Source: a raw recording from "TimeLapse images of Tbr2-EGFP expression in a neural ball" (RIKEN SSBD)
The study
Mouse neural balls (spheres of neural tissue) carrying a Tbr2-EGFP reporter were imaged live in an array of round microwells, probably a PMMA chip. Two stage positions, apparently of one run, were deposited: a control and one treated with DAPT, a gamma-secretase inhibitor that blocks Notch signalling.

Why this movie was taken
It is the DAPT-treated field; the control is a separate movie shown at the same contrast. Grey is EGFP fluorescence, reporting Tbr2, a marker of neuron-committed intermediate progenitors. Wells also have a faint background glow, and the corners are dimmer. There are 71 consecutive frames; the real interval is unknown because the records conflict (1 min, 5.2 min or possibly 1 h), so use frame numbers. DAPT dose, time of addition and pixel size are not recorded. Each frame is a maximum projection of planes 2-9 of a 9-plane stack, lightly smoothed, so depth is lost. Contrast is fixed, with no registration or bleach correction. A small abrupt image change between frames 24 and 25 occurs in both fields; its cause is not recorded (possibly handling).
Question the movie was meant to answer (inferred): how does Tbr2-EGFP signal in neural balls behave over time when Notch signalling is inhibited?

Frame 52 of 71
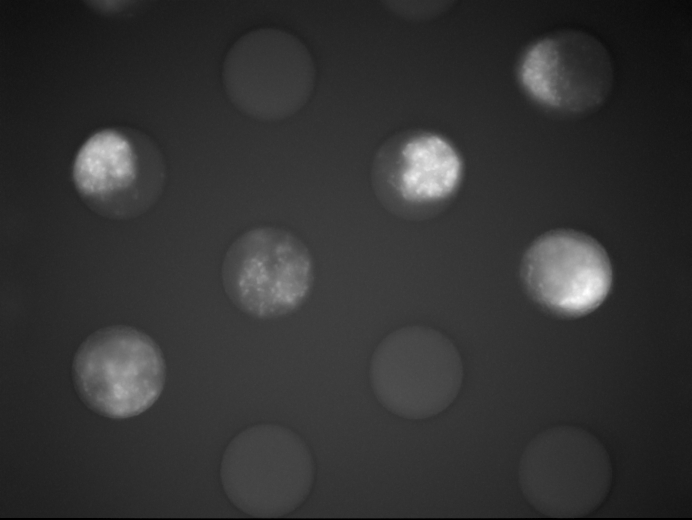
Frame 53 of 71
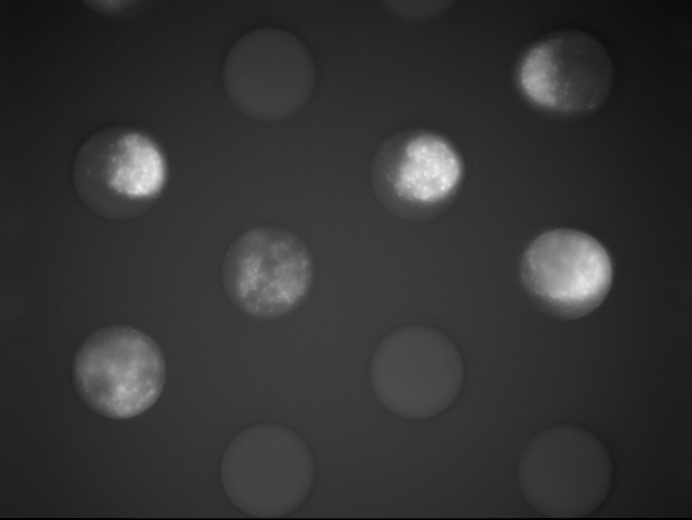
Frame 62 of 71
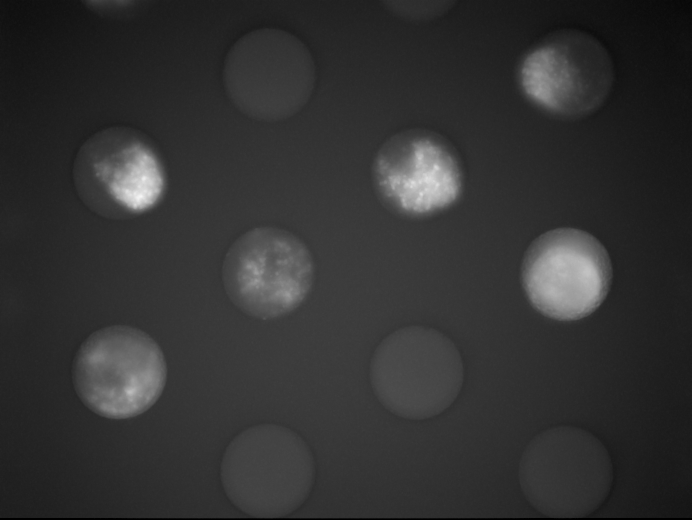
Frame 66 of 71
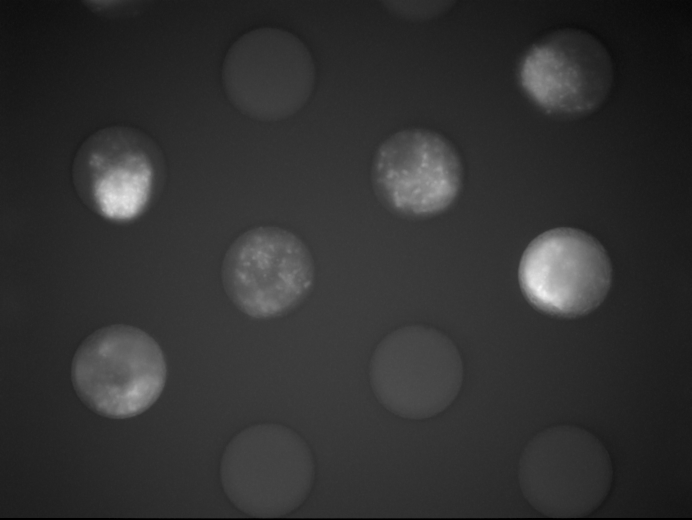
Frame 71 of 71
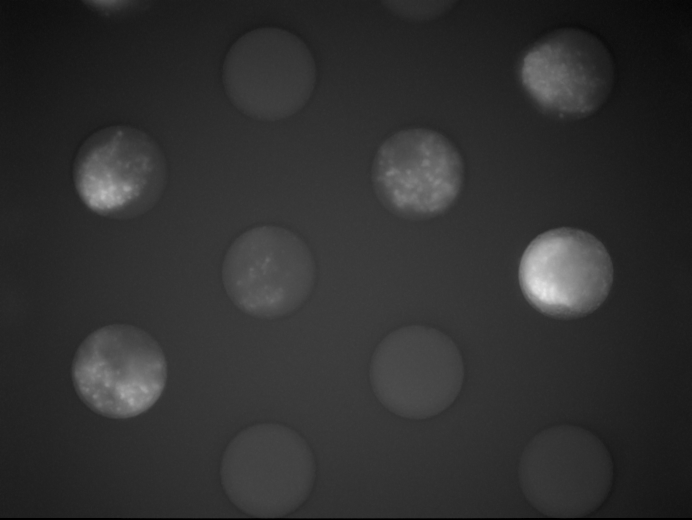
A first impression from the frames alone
Tbr2-EGFP collapses ball by ball, faster than EGFP turnover should allow. Seen: the right-hand compact ball fades from about frame 62, the central ball from about 67 and the left-hand compact ball from about 69, while the far-right, lower-left and initially faint balls keep much of their signal. Notes report no collapse in the untreated field. Known: EGFP is long-lived and is inherited by young neurons, so an end to new commitment should not erase it within a few frames. Inference: something acts on cells already labelled, such as death with EGFP leakage, detachment, acidification that quenches EGFP, or loss from the imaged planes. Each ball seems to cross its own threshold, which a uniform lamp or bleaching fault would not produce.

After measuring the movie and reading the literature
Some treated neural balls abruptly lose green signal
Three of six neural balls treated with a Notch-pathway blocker lost about 43-80% of their green neuron-precursor signal within a few frames late in the movie, one after another, whereas none of four untreated balls did; cell death is the simplest guess, but neither death nor a role for the drug was tested.

Not available: a viability marker, a constitutive label, the raw planes and a second treated field. Not achieved: following bright spots through the main drop, in any of the three balls. So the loss is measured, but its mechanism and cause are not.

What is seen. After a steep rise around frames 35-50, six treated balls reach a plateau of Tbr2-EGFP. Three of the six then lose it abruptly: net of well glow, by frame 71 the right ball keeps 35% of its frame-60 value (onset 62), the central 20% (onset 66-67), and the left 57%, still falling (onset 68-69). The other three keep 88-96%, and the four control balls 95% or more. The first reader's description and frames are correct.

Could the processing have made it? A lamp, bleaching or display fault is ruled out by flat empty wells and stable neighbours. Defocus is argued against: sums fall alike at three radii, the surrounding background does not rise, and texture relative to signal increases. But a maximum projection does not conserve light, so cells leaving the stack remain possible.

What happens inside. The right ball spreads, rearranges while it loses most signal, and stands still only after frame 64; thereafter 9 of 11 spots followed to the end dim in place. The central ball's pattern reshuffles and the left dims while moving. Several apparent death signs are unspecific: two control balls also sit still, the top-right ball's bright area grows without collapse, and the glow filling the right well is confounded with its spreading.

Reading. The steepest half-lives are about 2-4 frames, faster than native EGFP turnover at any candidate interval (established knowledge); GFP outlasts Eomes mRNA in an Eomes-EGFP mouse. Switching off Tbr2 alone is thus unlikely unless the reporter is destabilised. GFP loss on necrotic rupture is known (PMC4234664). I put death with EGFP loss at about 0.55 and loss of cells from view at about 0.2.

What fails. A threshold is not supported: the central ball collapses from at most 31 net counts, while a treated ball at 113 and a control ball at 48 do not. DAPT dependence is unproven: 3 of 6 against 0 of 4, one-sided p = 0.17. Light damage fits the first two failures but not the third or the surviving controls.

The record is silent and the source paper was not found. DAPT pushes enteric neurospheres toward neurons. What is left as new is only a staggered collapse in three balls, and late death in small cultures would be ordinary.

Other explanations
1. Cells or fragments come away and leave the imaged volume; about 0.2. For: in all 3 balls the pattern cannot be followed through the main drop; projection hides depth. Against: no bright debris outside wells in frames viewed, no rising haze, no loss of sharpness, and R keeps dimming in place after f64.

2. Acidification or quenching of EGFP; about 0.12. For: R's loss spans most of the ball f61-64. Against: neighbours in the same medium are unaffected. Not testable here.

3. Tbr2 switched off as cells mature; about 0.08 (higher if EGFP is destabilised). Against: rate; PMC3583225 reports GFP protein outlasting Eomes mRNA.

4. Focus, bleaching, lamp or display; about 0.05. Against: empty wells, neighbours, relative texture.

On cause (separate question): drug, crowding/nutrients and light damage are all open. R and C have the brightest background among treated balls (140, 148) and fail first, but L (130) fails while lower-left (136) survives, and control balls at 142-150 survive.

The reader's 'own threshold': not supported. C collapses from at most 31 net counts; far-right (113), lower-left (61) and control c1 (48) do not. Different onset times are seen; a threshold is not.

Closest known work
Nearest: PMC4234664 (opened, excerpts): necrotic rupture releases GFP from gastric cancer cells and lowers fluorescence, used as a necrosis marker. Same: reporter loss from already labelled cells. Differs: cancer cells, light-triggered killing, dead stain used. Left as new: only the staggered collapse in 3 of 6 DAPT-treated neural balls, without proof of death.

PMC3583225 (opened, excerpts): GFP protein persists after Eomes mRNA falls in Eomes::eGFP cortex. Same kind of reporter (same line unknown); no DAPT, no collapse.

PMC3553067 (opened, excerpts): 20 uM DAPT for 96 h makes gut neurospheres divide less and form more neurons. Same drug and format; enteric cells, endpoint assays; passages read mention no collapse.

PMC8313239 (opened, excerpts): Tbr2-GFP transcriptomes; cites apoptosis of intermediate progenitor daughters. No DAPT or live imaging in passages read.

PMC6224347 (opened, excerpts): neuron survival scored from H2B-GFP nuclei; method parallel only.

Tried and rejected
- Lamp, bleaching, display: rejected.
- Spread or defocus: argued against by aperture sums, surrounding haze and relative texture; projection prevents full exclusion.
- Wave crossing the ball: difference maps of R show loss over most of the ball at once; not mapped in C or L.
- Leakage glow: dropped as evidence, confounded with spreading.
- Motion arrest as a death sign: dropped; R only, after f64, and also in control c4 and c1.
- Spreading as a forerunner: R clear, C slight, L little; top-right grows without collapse.
- In-place dimming: shown only for R after f64.
- Reporter-level threshold and illumination alone: do not fit.
- Partial ball at the top edge: too cropped.
- Four-frame ratios for top-right and c2: meaningless near-zero baselines.

